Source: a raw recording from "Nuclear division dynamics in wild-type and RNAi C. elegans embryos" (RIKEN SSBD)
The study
A collection of 3D time-lapse recordings of early C. elegans embryos, either wild type or with one gene silenced by RNAi, made to measure nuclear division dynamics.

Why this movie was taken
It is one recording of many and was not chosen for what it shows, so it may be uneventful. It films one embryo after RNAi of ykt-6 (B0361.10). The imaging is label-free DIC: there is no fluorescent marker, and grey levels reflect optical relief, not the amount of any molecule. The six panels are six focal planes of the same embryo, 3.5 µm apart, in reading order, so a nucleus can pass from one panel to the next. Scale is 0.158 µm per pixel as stated; frames were later shrunk. There are 175 frames, 40 s apart, from 0 to 116.0 min; time since fertilisation is not recorded. Anterior is not marked. Each frame was divided by its median brightness, so overall brightness cannot be compared between frames. In this copy 144 frames are missing and black, leaving about 31 usable, so fast events may fall in gaps.

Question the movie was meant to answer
When and where do nuclei divide in an early embryo after ykt-6 RNAi, and do timing or arrangement differ from wild type?

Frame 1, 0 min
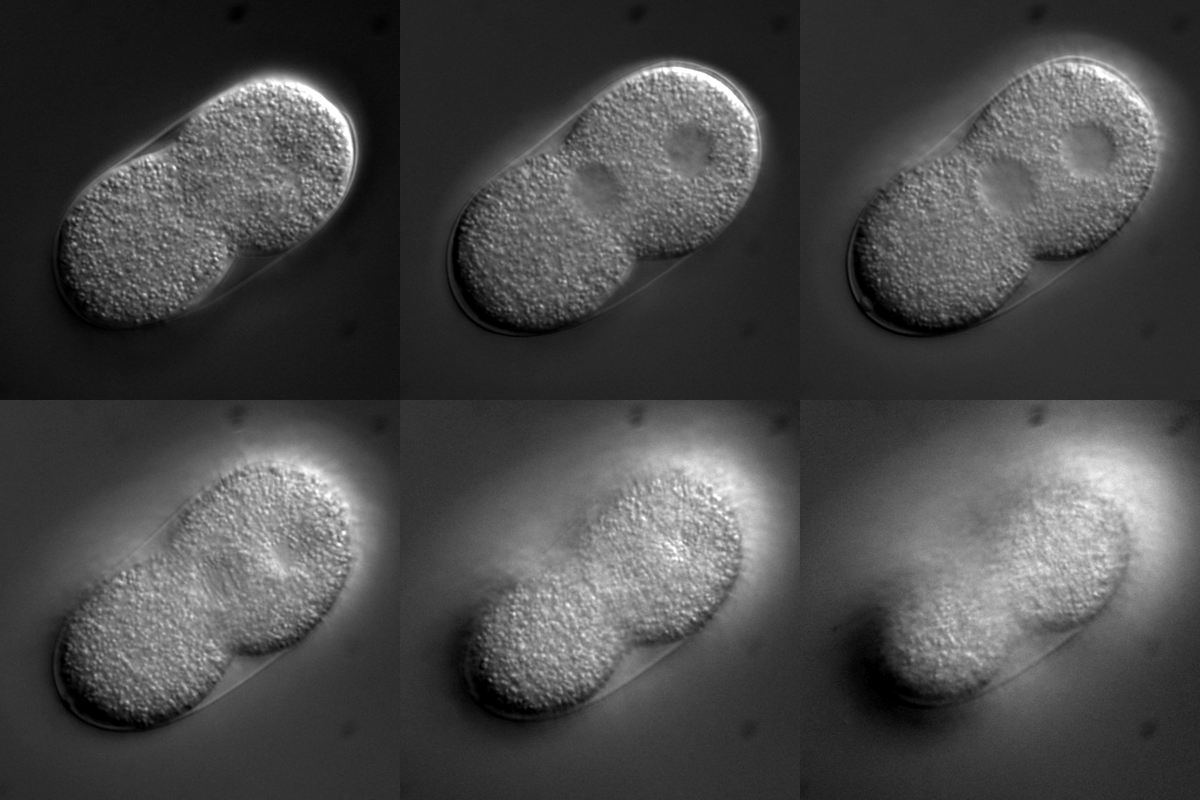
This is a fertilised *C. elegans* egg, still one cell, caught during pronuclear migration. Two round, smooth nuclei exclude the yolk granules that roughen the cytoplasm: one lies inside one lobe, the other close to the deep waist, and the opposite lobe has none in any plane. That fits a pseudocleavage furrow, a transient actomyosin constriction during polarisation, better than a two-cell embryo; no complete membrane crosses the waist.

In wild type, the sperm's centrosomes cue polarity at the future posterior, and dynein draws the oocyte pronucleus along their microtubules toward the sperm pronucleus. So the nucleus near the waist is probably maternal, the other paternal, and the empty lobe anterior. A small body under the eggshell at the empty lobe's pole, possibly a polar body, agrees with this.

The pronuclei should next meet, centre and rotate, and an off-centre spindle should split the zygote into a larger AB and a smaller P1, which normally divides after AB. YKT-6 is an R-SNARE that, in other systems, drives membrane fusion in Golgi, endosomal and autophagic traffic. Its loss could impair membrane supply for cytokinesis, or the eggshell, more directly than the nuclear clock. Nothing here is clearly abnormal yet.

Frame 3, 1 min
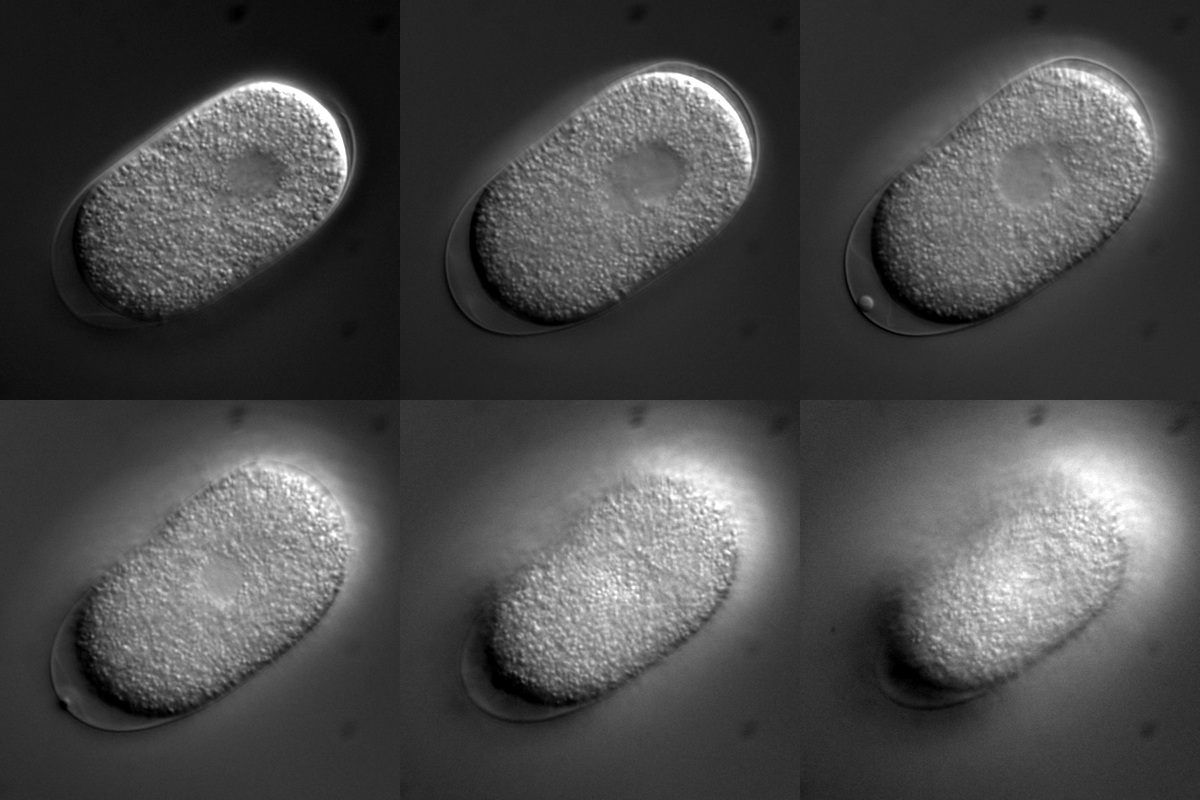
The zygote has brought its pronuclei together and let the pseudocleavage furrow relax. The two clear, granule-free areas that were well separated now form one broad area behind mid-length. Its outline shifts through the focal planes, as expected if the pronuclei lie partly over one another. Both nuclei have moved: the presumed maternal one posteriorly, the paternal one toward the centre. In wild type, dynein pulls the maternal pronucleus along sperm-centrosome microtubules, and the pair then centres, so this motor system is probably working here.

The waist has gone without leaving a membrane, confirming a transient furrow rather than failed or completed division. Cortical tension at the waist probably fell, so cytoplasm refilled it and both ends drew back from the eggshell, most at the presumed anterior. The small body is now plain in that gap and looks like a polar body. Meeting and furrow loss together look normal; no *ykt-6* defect is evident yet.

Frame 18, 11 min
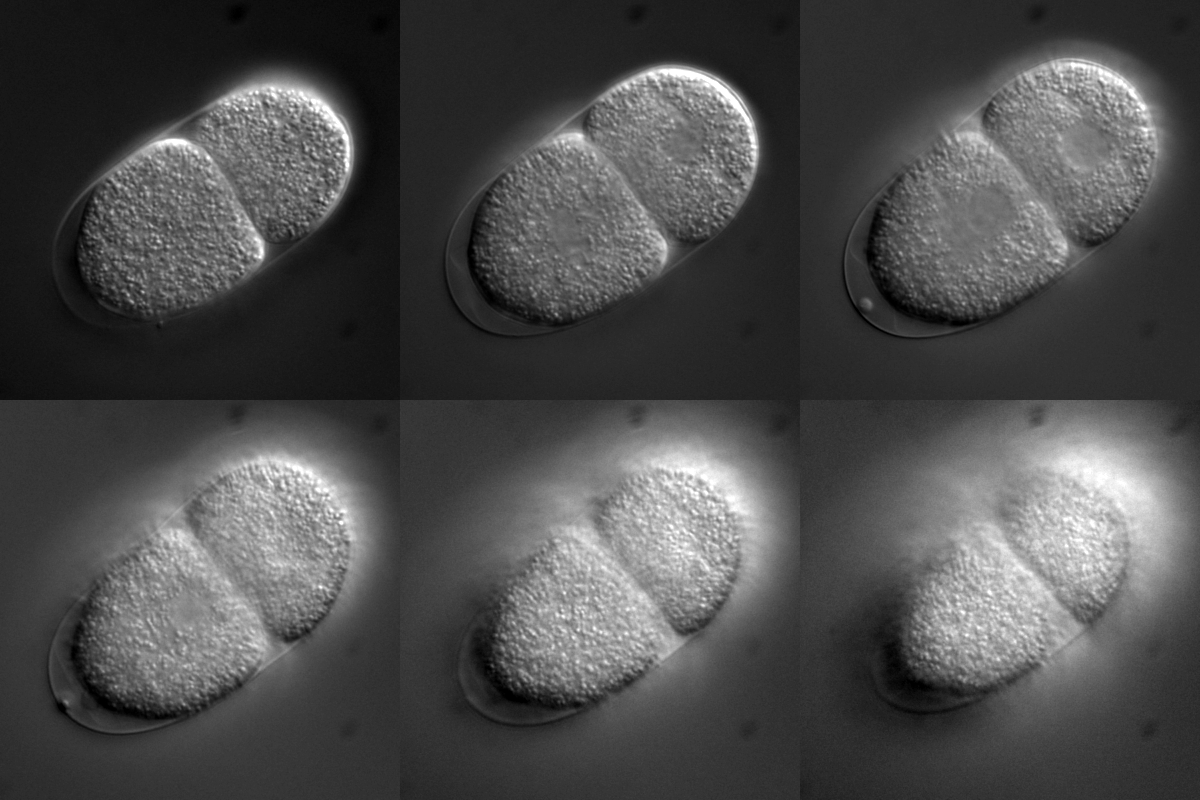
The zygote has completed its first mitosis and cytokinesis, dividing asymmetrically into a larger cell at the polar-body end and a smaller one opposite. At 5 min the pronuclear outlines had gone and a clear, yolk-free band lay along the embryo's long axis, with granules drawn into rays around it, as expected of a mitotic spindle and its asters. The larger daughter is probably AB and the smaller P1, which supports the provisional axis. A continuous boundary now crosses the embryo in every plane, so unlike the pseudocleavage furrow, this one appears to have closed fully.

The axial spindle shows that centration and rotation had finished by 5 min; anaphase and furrowing fell in the gap. In wild type, PAR polarity makes cortical dynein pull harder on the posterior spindle pole; the unequal daughters suggest this still works. Each daughter has a granule-free region near its middle, broad and soft-edged in AB, smaller in P1, probably a re-forming nucleus with surrounding centrosomal cytoplasm.

Roughly ten minutes from pronuclear meeting to two cells is near wild-type pace. Closure means that membrane supply sufficed, whether because YKT-6 is dispensable here or only partly depleted.

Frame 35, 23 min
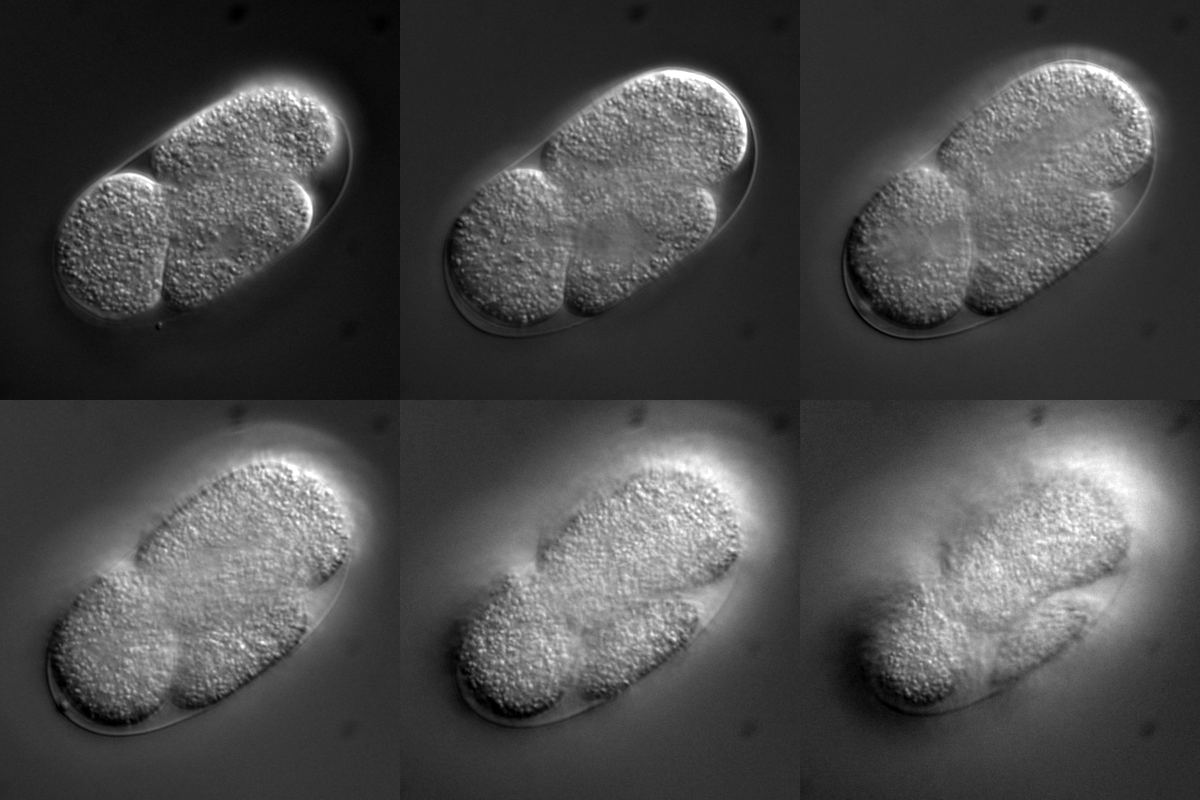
AB has divided ahead of P1, so the embryo is passing through its three-cell stage while P1 is still in mitosis. AB's probable daughters are the rounded cell at the polar-body end (ABa) and the cell pushed along one flank (ABp). Each has a soft-edged, granule-free centre, probably centrosomal cytoplasm and a re-forming nucleus; these lie in different planes, so AB's division axis was tilted in depth.

P1 has lengthened along the opposite flank and holds a narrow clear band on its long axis, as an anaphase spindle would exclude yolk, but no furrow crosses it yet. In wild type, PAR-dependent differences in cell-cycle regulators and checkpoint activity let AB lead by about two minutes, while P1's spindle rotates onto the long axis. Both features seem preserved after *ykt-6* RNAi. The skew, probably forced by the eggshell, tentatively makes ABp's side dorsal. The ABp–P1 border is indistinct in middle planes, though clear in the last.

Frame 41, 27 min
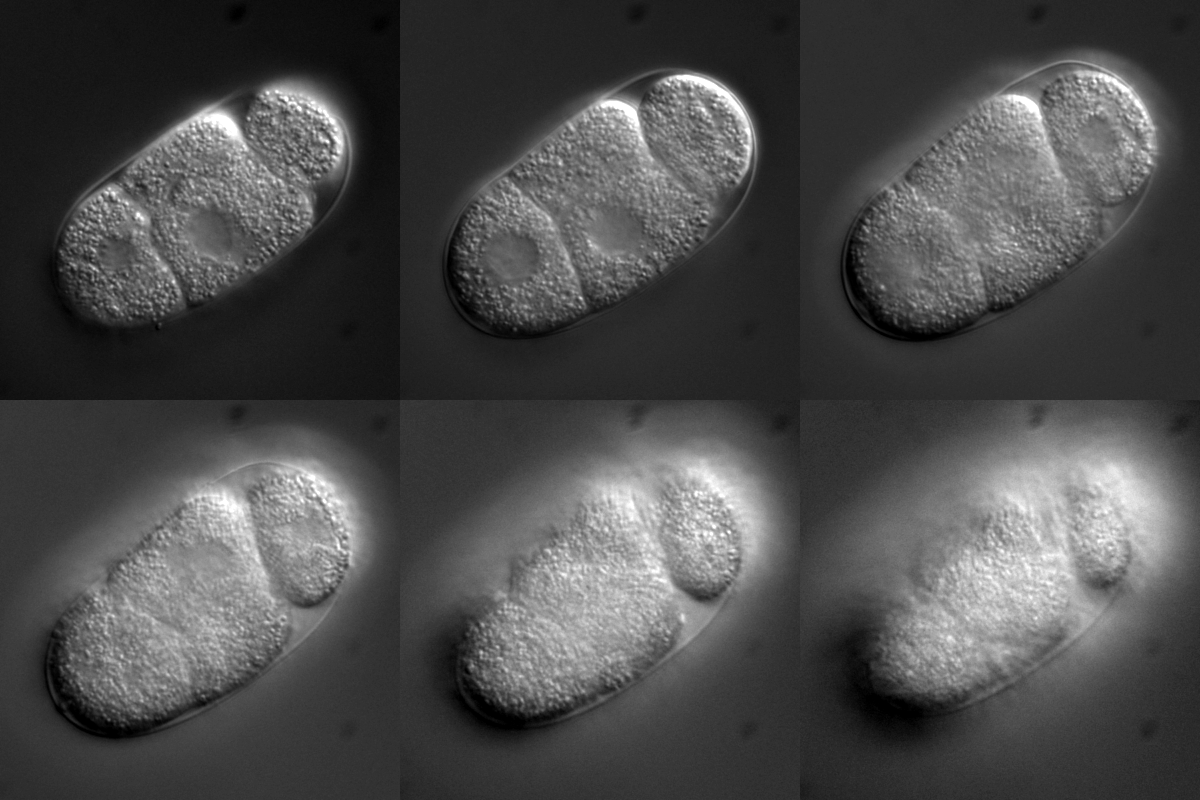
P1 has divided, giving the four-cell embryo: a smaller cell, P2, now occupies the posterior end behind a complete boundary, and its larger sister, EMS, lies between P2 and ABa. This supports the earlier reading of P1's clear band as a spindle on the long axis. The unequal sisters suggest that P1, like the zygote, still positions its spindle asymmetrically.

ABa and ABp now have rounder, better-defined granule-free nuclei, consistent with re-formed envelopes and interphase. P2's nucleus shows in middle planes, and a softer clear area there is probably EMS's. The cells have also flattened against one another and the eggshell, as expected when mitotic cortical tension falls and adhesion spreads the contacts.

The ABp–EMS border is hard to trace, probably because these cells overlap obliquely in depth; a cytokinesis defect is less likely, since the two were separate in the last plane at 23 min. Division order and layout still resemble wild type after *ykt-6* RNAi.

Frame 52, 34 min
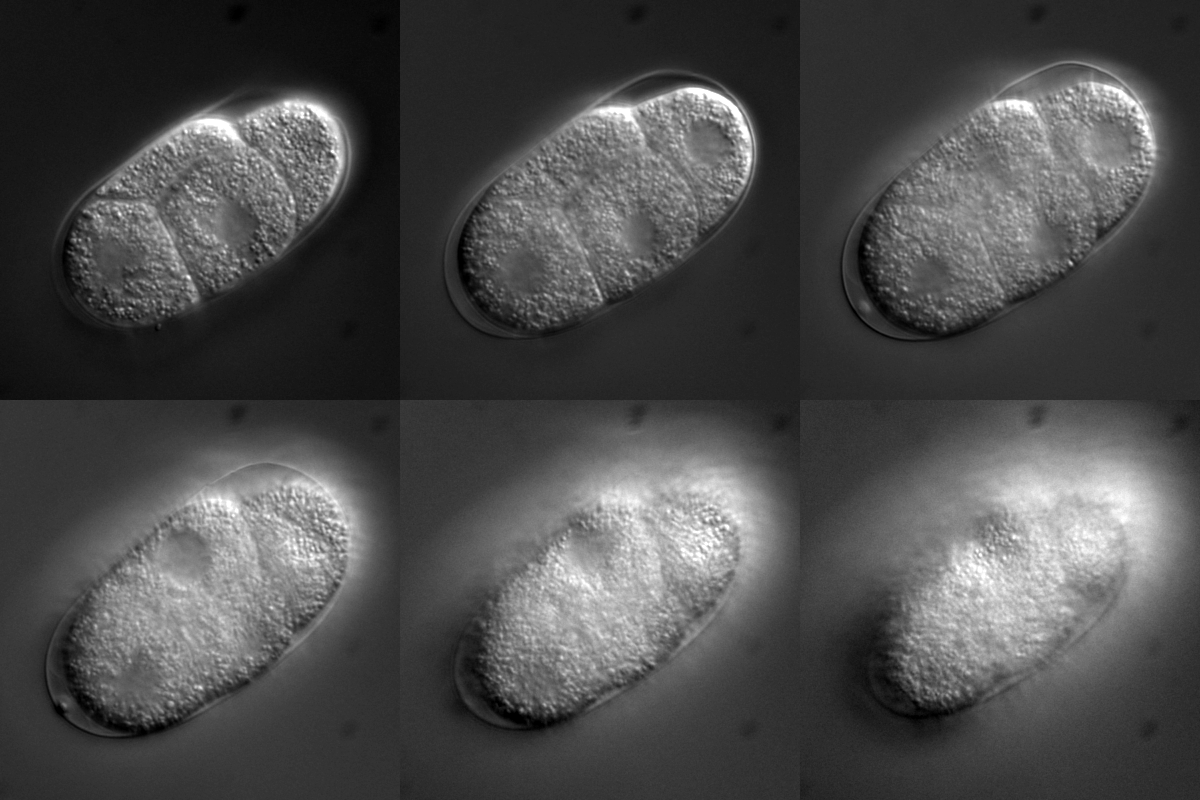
The embryo has probably stayed at four cells while its cells rearranged into the wild-type-like diamond, and ABa and ABp now appear to be approaching or entering mitosis. In the first plane, ABa meets a cell along the opposite flank from ABp. This is probably EMS, since its clear area persists in deeper planes where EMS's lay at 27 min. An arc of membrane now separates it from ABp, supporting the earlier view that their border was hidden by oblique overlap rather than missing.

ABa and ABp have lost their crisp nuclear outlines, and their softer granule-free areas continue through several planes. Enlarging centrosomes and envelope breakdown could explain this, with spindles directed in depth, as expected for left–right divisions. Completed divisions are possible, but no furrow between daughters is clear. P2 keeps a rounder nucleus, consistent with its slower cycle.

The cell mass has drawn back from the anterior eggshell and filled the gap beside P2, probably through changing contacts and cortical tension. No *ykt-6* defect is evident.

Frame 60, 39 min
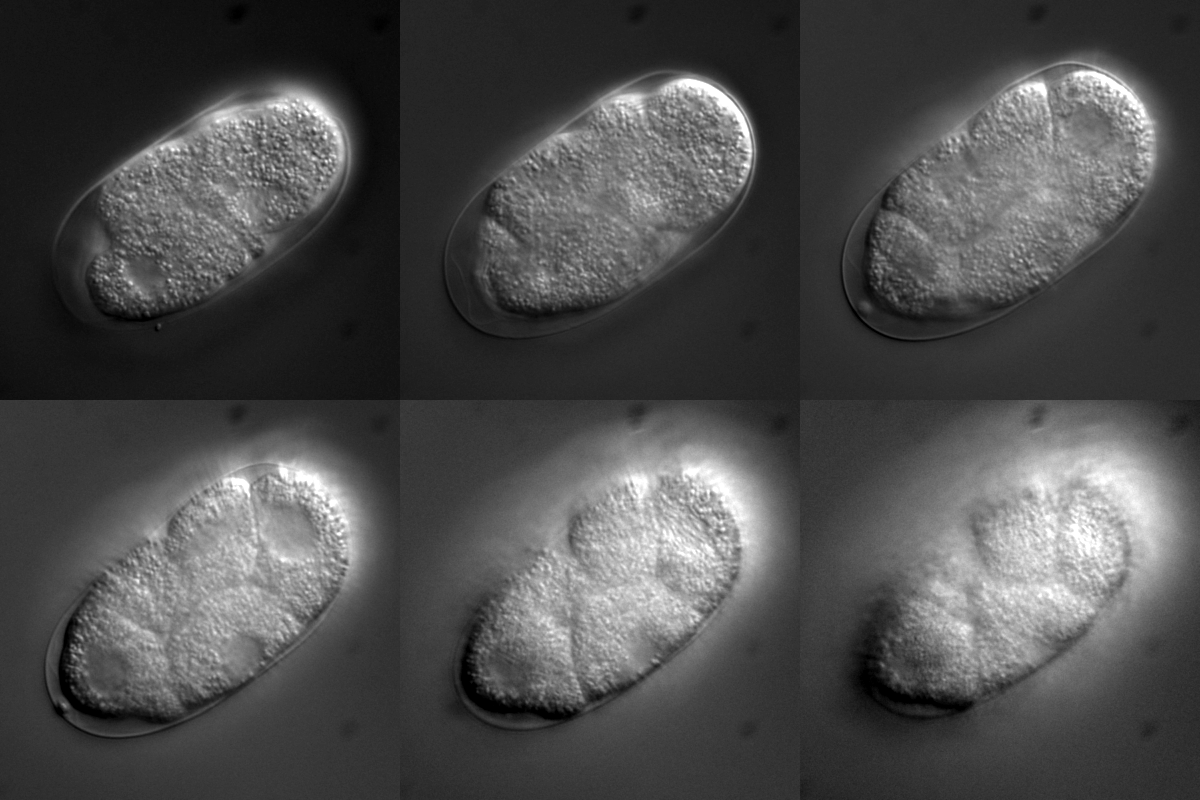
ABa and ABp have most likely completed their divisions, taking the embryo to about six cells. Furrows absent at 34 min now cut the anterior half in several planes, so those softened nuclei were probably mitotic, not finished divisions. One nucleus-bearing anterior cell lies in the shallowest plane and another in the deeper planes, as expected for ABa daughters separated in depth. On the presumed dorsal flank, a mid-length cell with its own nucleus lies in the deep planes and is probably an ABp daughter. Its sister should lie shallower, but I cannot outline it well enough to score the wild-type chiral skew of these left–right divisions.

On the opposite, presumed ventral flank, a rounded cell now bulges outward in the deep planes between an ABa daughter and P2. It occupies the place of EMS's nucleus at 34 min, so it is probably EMS, still undivided and rounding as cortical tension rises toward mitosis. P2 keeps a clear, round nucleus and shows no furrow, consistent with its later division. The shallow anterior cells have pulled further from the eggshell, probably through mitotic rounding. Order and pace still resemble wild type after *ykt-6* RNAi.

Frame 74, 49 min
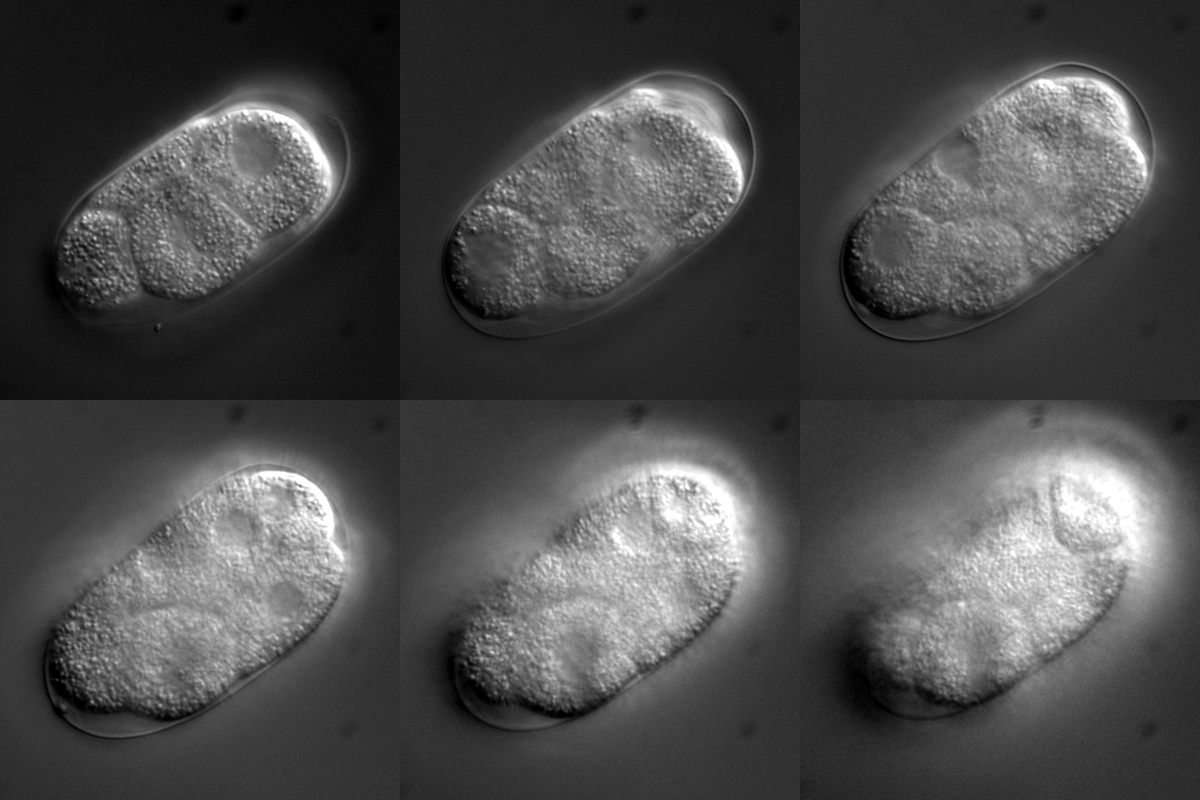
The embryo has probably reached about eight cells: EMS and P2 appear to have divided, and the AB descendants may be nearing their next mitosis. At 41 min EMS was rounded around a soft clear area and P2's clear area had broadened, as expected of cells entering mitosis; the posterior half, where P2's single large nucleus stood out, now holds several granule-free nuclei at different depths. A small, sharply outlined cell at the posterior end of the deepest plane is a candidate P3, with C its probable sister. On the presumed ventral flank one nucleus lies at mid-length and another behind it, where MS and E should lie after EMS divides along the long axis. Chromosome separation itself fell in a gap, so these names are provisional.

Further anterior, one shallow cell has a stretched clear band and another, deeper cell a broad, soft clear area. Both fit mitotic entry or spindle formation, whereas other cells keep rounder, interphase-like nuclei.

The shallow cells now press against the anterior eggshell and have left the posterior one, probably because dividing cells are repacking. The pace remains near wild type, so no *ykt-6* defect is evident.

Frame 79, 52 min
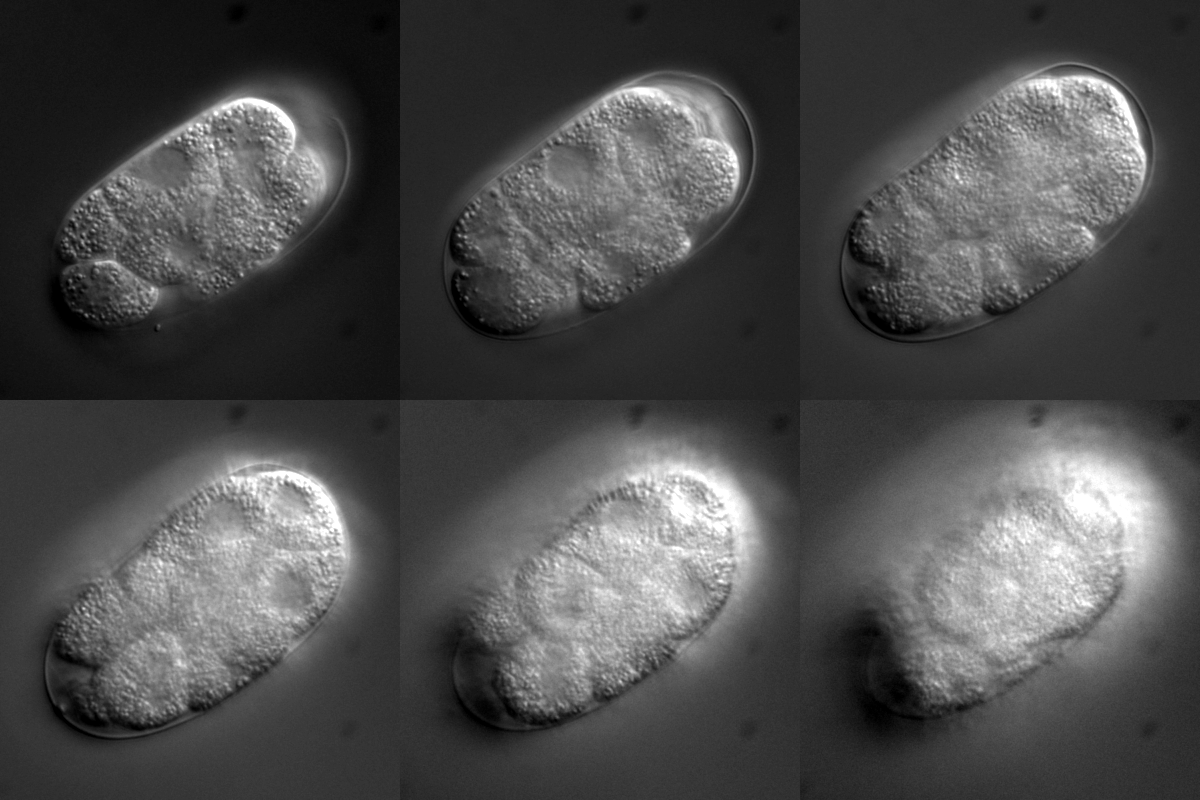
The AB descendants appear to have gone through a round of near-synchronous division, taking the embryo toward about twelve cells. At 49 min one shallow cell held a stretched clear band and a deeper anterior cell a broad, soft one. Now clefts cut the anterior half in several planes, a small, rounded cell stands apart at the anterior pole, and a fine boundary runs beside a newly compact clear area in the deep planes. This supports the earlier mitotic reading, although chromosome separation fell in the gap and some furrows may still be closing.

Several deeper granule-free nuclei toward the posterior persist, consistent with the slower cycles of the EMS and P2 descendants. The shallow posterior cell has lost its clear nucleus and a cleft now indents that end; division or repacking could explain this. The candidate P3 is no longer sharply outlined, so its identity remains open.

AB rounds about 13–15 min apart, with furrows forming, still resemble wild type after *ykt-6* RNAi.

